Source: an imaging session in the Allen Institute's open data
# Shallow VIP cells that burst as the pupil narrows, and a population that often surges when the eye moves

VIP interneurons are known as the arousal cells of the cortex. They fire when a mouse runs and its pupil widens, and by inhibiting somatostatin (SST) interneurons they release the excitatory cells nearby. Most of the VIP cells in this mouse fitted that description. About one in five could do the opposite. These cells lay mostly within 100 µm of the brain surface and were no more active than the rest through an hour of a visual task. Then, as the mouse sat motionless in front of a film and its pupil shrank, they broke into large bursts, together, in two visual areas.

The task held a second surprise. The population responded modestly to the events the experiment was built around, a changed picture and a missing one. It was far more active after some of the rare moments when the mouse moved its eye.

## The cells and the task

The cells belong to primary visual cortex (V1) and the neighbouring lateromedial area (LM) of one adult male mouse. A calcium indicator, GCaMP6f, reported their activity about 11 times a second at seven depths from 71 to 274 µm. There were 79 plausible cell bodies, 47 in V1 and 32 in LM. Activity is given as the percentage rise in fluorescence over baseline (ΔF/F), a measure that here understates sustained activity.

A natural picture flashed for a quarter of a second every 0.75 s, and the mouse earned water by licking when the picture changed. Occasionally a flash was omitted. Five minutes of grey screen came before and after the task, and ten repeats of a 30-second film ended the session. The mouse ran only in slow bouts, typically at about 5 cm/s.

This was the mouse's third session with these eight pictures, so they were no longer new but were not the set it had trained on. That matters because VIP cells are known to be driven by novel pictures and suppressed by familiar ones, ramping up in the gaps between them instead (Garrett et al., 2020, eLife).

The mouse was impatient. It licked in bouts separated by about 3.5 s and spoiled 84% of trials by licking early. It still saw the changes. It licked within 0.9 s after 97% of them, against 37% of unchanged pictures following a wait of three seconds or more. Many licks missed the 0.75 s deadline, however, so it earned water on only 70% of changes.

## 1. A shallow group of VIP cells prefers low arousal

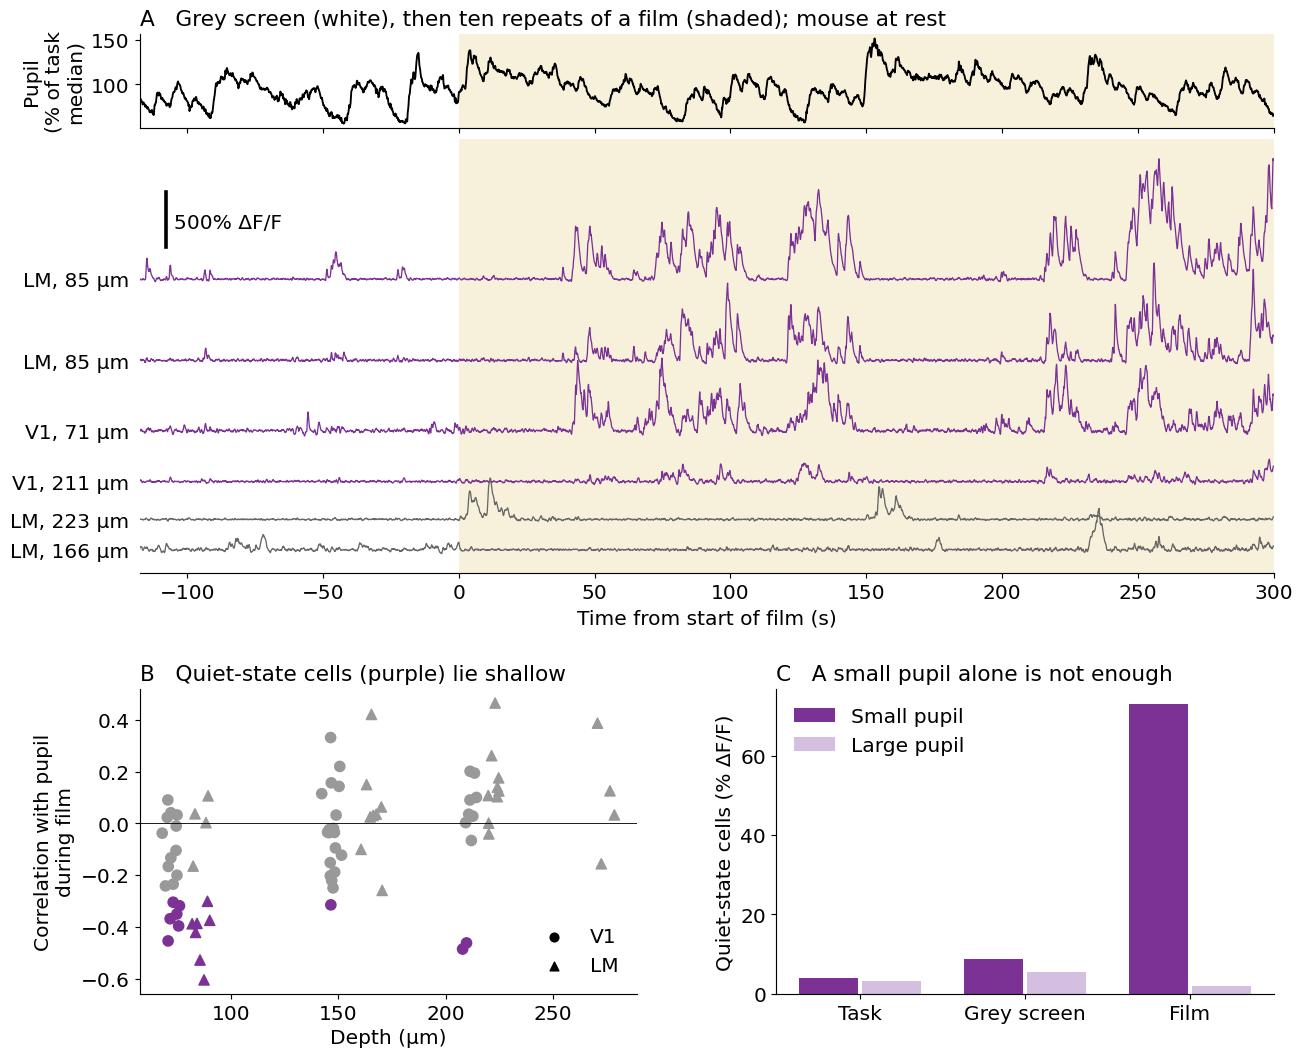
During the film the mouse neither ran nor licked, and its pupil drifted between wide and narrow. Sixteen cells became more active as the pupil narrowed, with correlations between −0.3 and −0.6. I call them quiet-state cells (purple in the figure). Together they averaged 73% ΔF/F when the pupil was small and 2% when it was large. Three cells supplied about 60% of that activity, and the median member went from 33% to under 1%. The other 63 cells averaged 4% in both conditions, although four of them, all deeper, clearly followed dilation in the textbook way.

Depth predicted which cells behaved like this. Quiet-state cells made up 13 of the 29 cells at 71–85 µm, around the border of layer 1, but only 3 of the 50 deeper cells. The trend held in each area and did not arise from shallow cells being brighter. It looks like a gradient, so the exact count depends on where the line is drawn: 28 cells qualify, 18 of them shallow, if slow swings in fluorescence are included. The three extreme cells were all shallow (top traces in panel A), and averaged 83–165% over the film against 4–10% over the task. One peaked above 1,000%.

The preference was stable through the film. All 15 cells that met the criterion in the first half kept a negative relation to the pupil in the second half. The brain barely moved during the film. The surrounding mesh of VIP fibres carried the same bursts, but the rise in the cell bodies was about 7 to 75 times larger, too large to be spillover.

Other work offers a possible identity. Bugeon et al. (2022, Nature) found that VIP cells in V1 were more active during running, with one exception: a putative layer 1 type expressing reelin, which preferred still, synchronized states. Across interneuron types, that preference went with more inhibitory receptors for acetylcholine. The quiet-state cells may be this type, released when acetylcholine falls. Their depth and behaviour fit, but nothing here identifies them molecularly.

## 2. Their bursts appear with the film but barely follow its scenes

A small pupil was not enough. In the resting mouse with a small pupil, quiet-state cells averaged only 9% on the grey screen and 4% during the task, against 73% during the film (panel C). Just before the film began, the pupil narrowed deeply several times and the cells gave only a few small transients.

Yet the group hardly tracked what the film showed. Its activity correlated at just 0.04 from one repeat to the next, no better than chance, with at most a faint tendency for bursts to start at the same scenes. The same 30 seconds of footage produced an average of under 1% on one showing and 87% on another. The average pupil size on each showing predicted this closely (rank correlation −0.93).

Bursts came 46 times a minute when the pupil was small and fewer than twice a minute when it was large. Within an episode they were typically a second apart. The V1 and LM members of the group rose and fell together (correlation 0.79), with no delay resolvable at this frame rate.

One guess is that continuous visual input, arriving in a drowsy cortex, sets off waves of synchronized activity that cross area borders. The film would supply the drive and the network would largely choose the timing. There is a serious rival. The film came last, so the mouse may simply have been drowsier then, and equal pupil sizes under different screens need not mean equal states. Either way, a class of cells usually equated with alertness contains members that are most active when alertness seems low.

## 3. Gaze shifts accompany most of the largest surges of the task

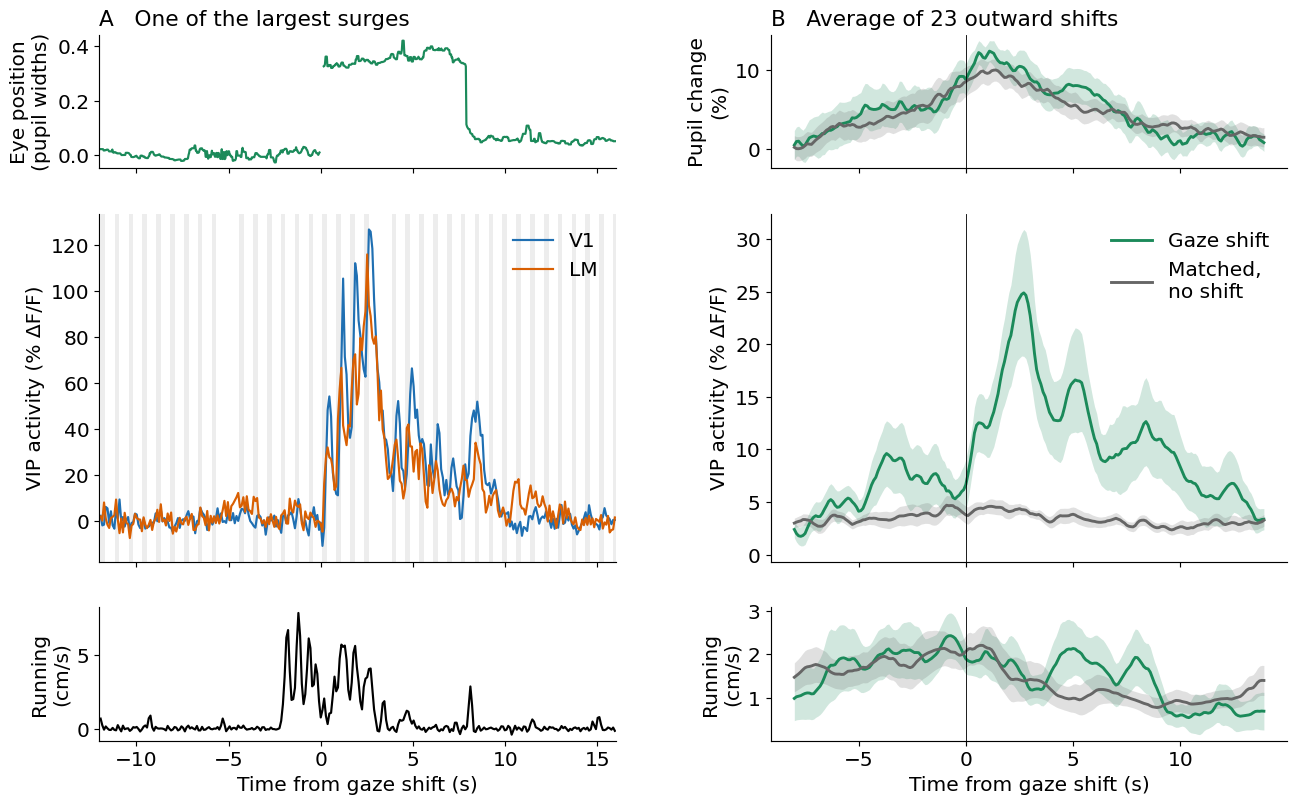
During the task, running raised the average cell from 2% to 8%. But some runs recruited almost nothing, while a few moments lit up much of the population for several seconds. Many of those moments came with an eye movement.

The eye made only 50 sudden horizontal shifts in the hour, typically by a quarter of the pupil's width. Twenty-three were well separated from earlier shifts and carried the eye away from its resting position. Over the next three seconds the population averaged 18% (11% for the median shift). At moments with similar running, pupil size and licking but no shift, it averaged 4% (p = 0.0003). Movement of the brain did not explain the difference. LM responded more strongly than V1, at 26% against 12%.

The average surge peaked at 25% about 2.5 s after the shift and took some ten seconds to subside. For comparison, the population peaked at 9% after an omission and 6% after a picture change. Nine of the 13 largest surges of the task coincided with a gaze shift, where chance would give about one. Shifts that brought the eye back produced no further rise on average.

The link was not obligatory. Six of the 23 outward shifts produced no excess activity. Shifts in one direction, which also tended to be larger, were followed by about 33%, and shifts in the other by only 9%. Activity was already somewhat raised beforehand (7% against 4%). One of the biggest surges came with running and a very wide pupil but no detected shift, although the eye was poorly tracked just then.

Eye movements are known to send V1 a non-visual signal through the pulvinar nucleus of the thalamus (Miura and Scanziani, 2022, Nature). A signal tied to the movement itself would not easily explain a surge that builds over seconds. Vision does seem to shape the surges. In V1 the surge in panel A pulsed with each flash (grey bars), and shifts over the same picture recruited slightly more similar sets of cells than other shifts did (similarity 0.09 against about −0.04). But the direction of the shift added nothing to that similarity, and both effects also appeared in ordinary running. Neither shows that displacing the picture is what starts a surge.

My guess is that a gaze shift makes an old picture locally new. After dozens of repeats on one patch of retina, the picture lands on unadapted inputs, and VIP cells treat it as novel. Alternatively, the shift may bring a low-contrast region into view, which VIP cells are known to favour (Millman et al., 2020, eLife). A burst of arousal that the pupil and wheel fail to capture could equally drive both the eye and the cells.

## 4. During running, deeper cells in V1 and LM take turns

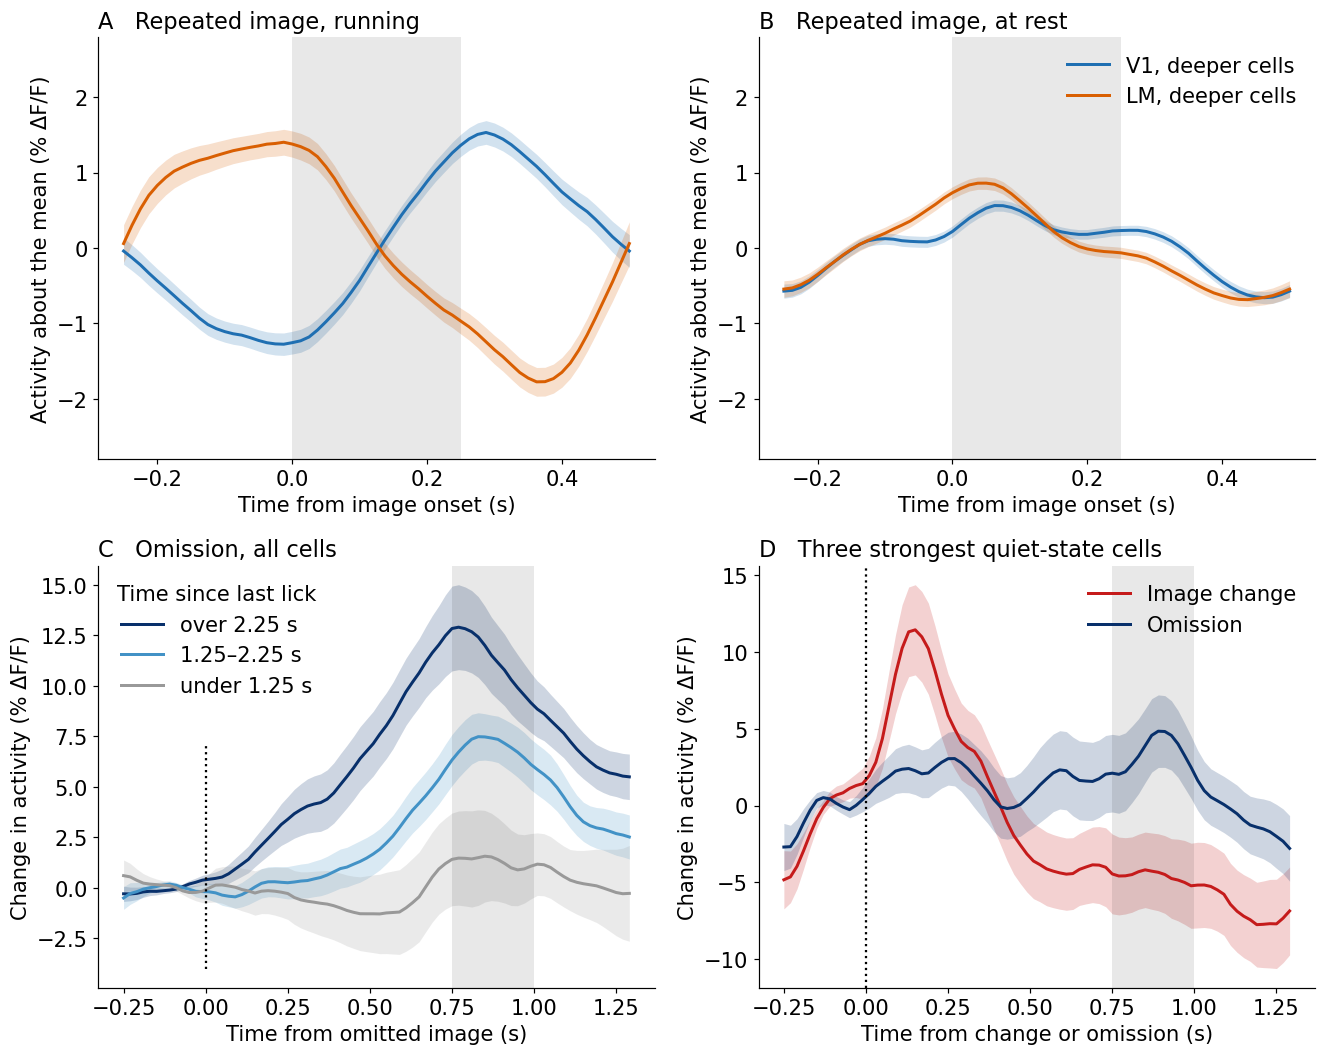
Most cells, 69 of 79, followed the rhythm of the flashes, and 50 were more active during some pictures than others. The rhythm was weak, typically 2–3%, although nine cells swung by more than 10% during running. Its timing separated the two areas.

While the mouse ran, V1 cells at 148–211 µm rose during the picture and peaked 0.29 s after its onset. LM cells at 166–274 µm rose during the grey gap, peaked as the picture arrived, and then fell (panel A). Each swing was about 3%, with the cells at 223 µm supplying most of it in LM. Twenty-three of these 29 V1 cells peaked later than 0.15 s, against 5 of the 21 LM cells. At rest the difference largely vanished, and both groups peaked about 0.05 s after onset with half the swing (panel B). Licking did not produce these patterns, which come from flashes with no lick nearby. The running mouse slowed by about a fifth after each flash, but the areas alternated just as clearly when it did not slow.

In the terms of Garrett and colleagues, V1 showed the pattern typical of novel pictures while LM showed the pattern typical of familiar ones, at the same moment and for six of the eight pictures. Running may bring VIP cells close enough to threshold to reveal their visual input. That input would be mainly excitation in V1 and mainly inhibition, perhaps from SST cells, in LM.

It is tempting to conclude that LM becomes familiar with pictures sooner than V1. One session cannot show that. The two patches of cortex may simply have viewed different parts of the pictures.

## 5. The response to a missing picture grows as the mouse waits

When a flash was omitted, 29 of the 79 cells ramped up through the lengthened gap until the next picture arrived. The ramp added 4.8% to the average cell. This much is standard for VIP cells.

Less expected was how much the ramp depended on the mouse's last lick (panel C). Compared with ordinary flashes, it added 0.4% when the mouse had licked within the previous 1.25 s, or about 2% without one omission that fell on a fading gaze surge. It added 3.3% after a wait of 1.25–2.25 s and 9.7% after a longer wait. Across 100 omissions free of licking, the rank correlation with waiting time was 0.41. The relation held in both areas and in the resting mouse, and running, pupil size and recent reward did not account for it. It was clear late in the session (0.54) but absent in the first half hour of the task.

The mouse's readiness rose over the same intervals. Its chance of licking at an unchanged picture went from 8% to 16% to 34%. After a long wait the omission itself drew a lick only 14% of the time, but the returning picture drew one on about 80% of the remaining occasions. The largest ramps therefore came when the mouse was poised to respond. For a given wait, though, the size of the ramp did not predict whether it licked.

Electrical recordings in this task suggest that such ramps continue the recovery from the previous picture, with no distinct response to the omission (Nitzan and Buzsáki, 2025, Science Advances). The present cells suggest that behaviour scales that recovery. A growing readiness to respond could push VIP cells upward, with each picture normally cutting the rise short. Alternatively, each lick could block the ramp for a second or two, although the cells were if anything more active just after licks.

## 6. Responses to changed and missing pictures are unrelated

At least 20 cells responded to a picture change within 80–200 ms, well before the typical lick, although the brain was already starting to move by the end of that window. Five of these 20 also ramped during omissions, close to the seven expected by chance, and the sizes of the two responses were unrelated across cells (correlation −0.02). These VIP cells therefore did not carry one common surprise signal, but neither did they divide into two exclusive sets.

The quiet-state cells stood out by rarely ramping. Only 2 of the 16 did so significantly during omissions, against 27 of the other 63. The difference is modest, but it is independent of the film that defined the group. Their responses to change were not reliably different from those of other cells, averaging about 5% against 3%. The three strongest film bursters each gave a brief change response of about 7–12% and no reliable omission ramp (panel D). Quiet-state cells were also nearly indifferent to running, with a median correlation of 0.01 against 0.12 for the rest.

One guess joins this to their film bursts. The quiet-state cells may respond mainly to abrupt volleys of excitation, whether from a new picture or from a synchronized cortex. The ramping cells may also receive a steady drive that shows whenever visual inhibition lifts.

## 7. Partnerships between cells partly persist without pictures

A blank screen did not silence these cells. In the resting mouse they averaged 5.7% on grey against 1.9% during the task, and 66 of the 79 were more active on grey. Part of this excess came in the first minute or so after the task ended. In the last minutes of grey the average was 3.2%. On balance, the stream of pictures, or the task itself, seems to have held VIP cells down.

Pairs of cells that fluctuated together on grey also tended to do so in the task. The two patterns of pairing correlated at 0.44 once running, pupil size and licking were discounted, against 0.07 for shuffled cells. The resemblance was weaker but still present for pairs split between V1 and LM (about 0.3). That suggests an input shared across areas, perhaps a part of arousal that the pupil and wheel miss.

The quiet-state group was only faintly visible before the film. Its members correlated with each other at about 0.15, and with other cells at about 0.10, both on grey and in the task. The other cells were about as closely coupled among themselves. During the film the group's mutual correlation rose to 0.56, so its tight coordination belonged to that period alone.

## 8. Few cells ignored the screen, and one only seemed to signal licking

Seven cells, all in the two upper depths of V1, showed no dependable response to flashes at rest, picture identity, change, omission or film scenes. Five of them still produced transients above 75% at some point, and one was a quiet-state cell. Their activity may be governed by internal state or by stimuli that were never shown. Completely silent cells are hard to see with this method, so the true unresponsive share may be higher.

The most striking apparent task cell was an impostor. This LM cell brightened by 36% on average at licks and looked like a strong detector of changes or rewards. But its signal had no calcium-like decay and copied the brain's displacement during licking almost exactly (correlation 0.96). A V1 cell dimmed by 16% in mirror image, and 23 cells shifted by more than 5%. These cells were almost certainly sliding in and out of focus. For that reason the session supports no claim about reward signals.

## What this adds

In this one mouse, the VIP label covered cells with opposite relations to arousal, graded by depth and coordinated across two areas. An average over all of them would have hidden that. Their activity in the task also varied strongly with the animal's own actions: whether it moved its eye, whether it ran, and how long ago it had licked. Whether any of this released excitatory cells from inhibition remains open, because only VIP cells were visible. Showing the film before the task would separate visual drive from drowsiness, and displacing a repeated picture while the eye is still would test the account of the gaze surges.

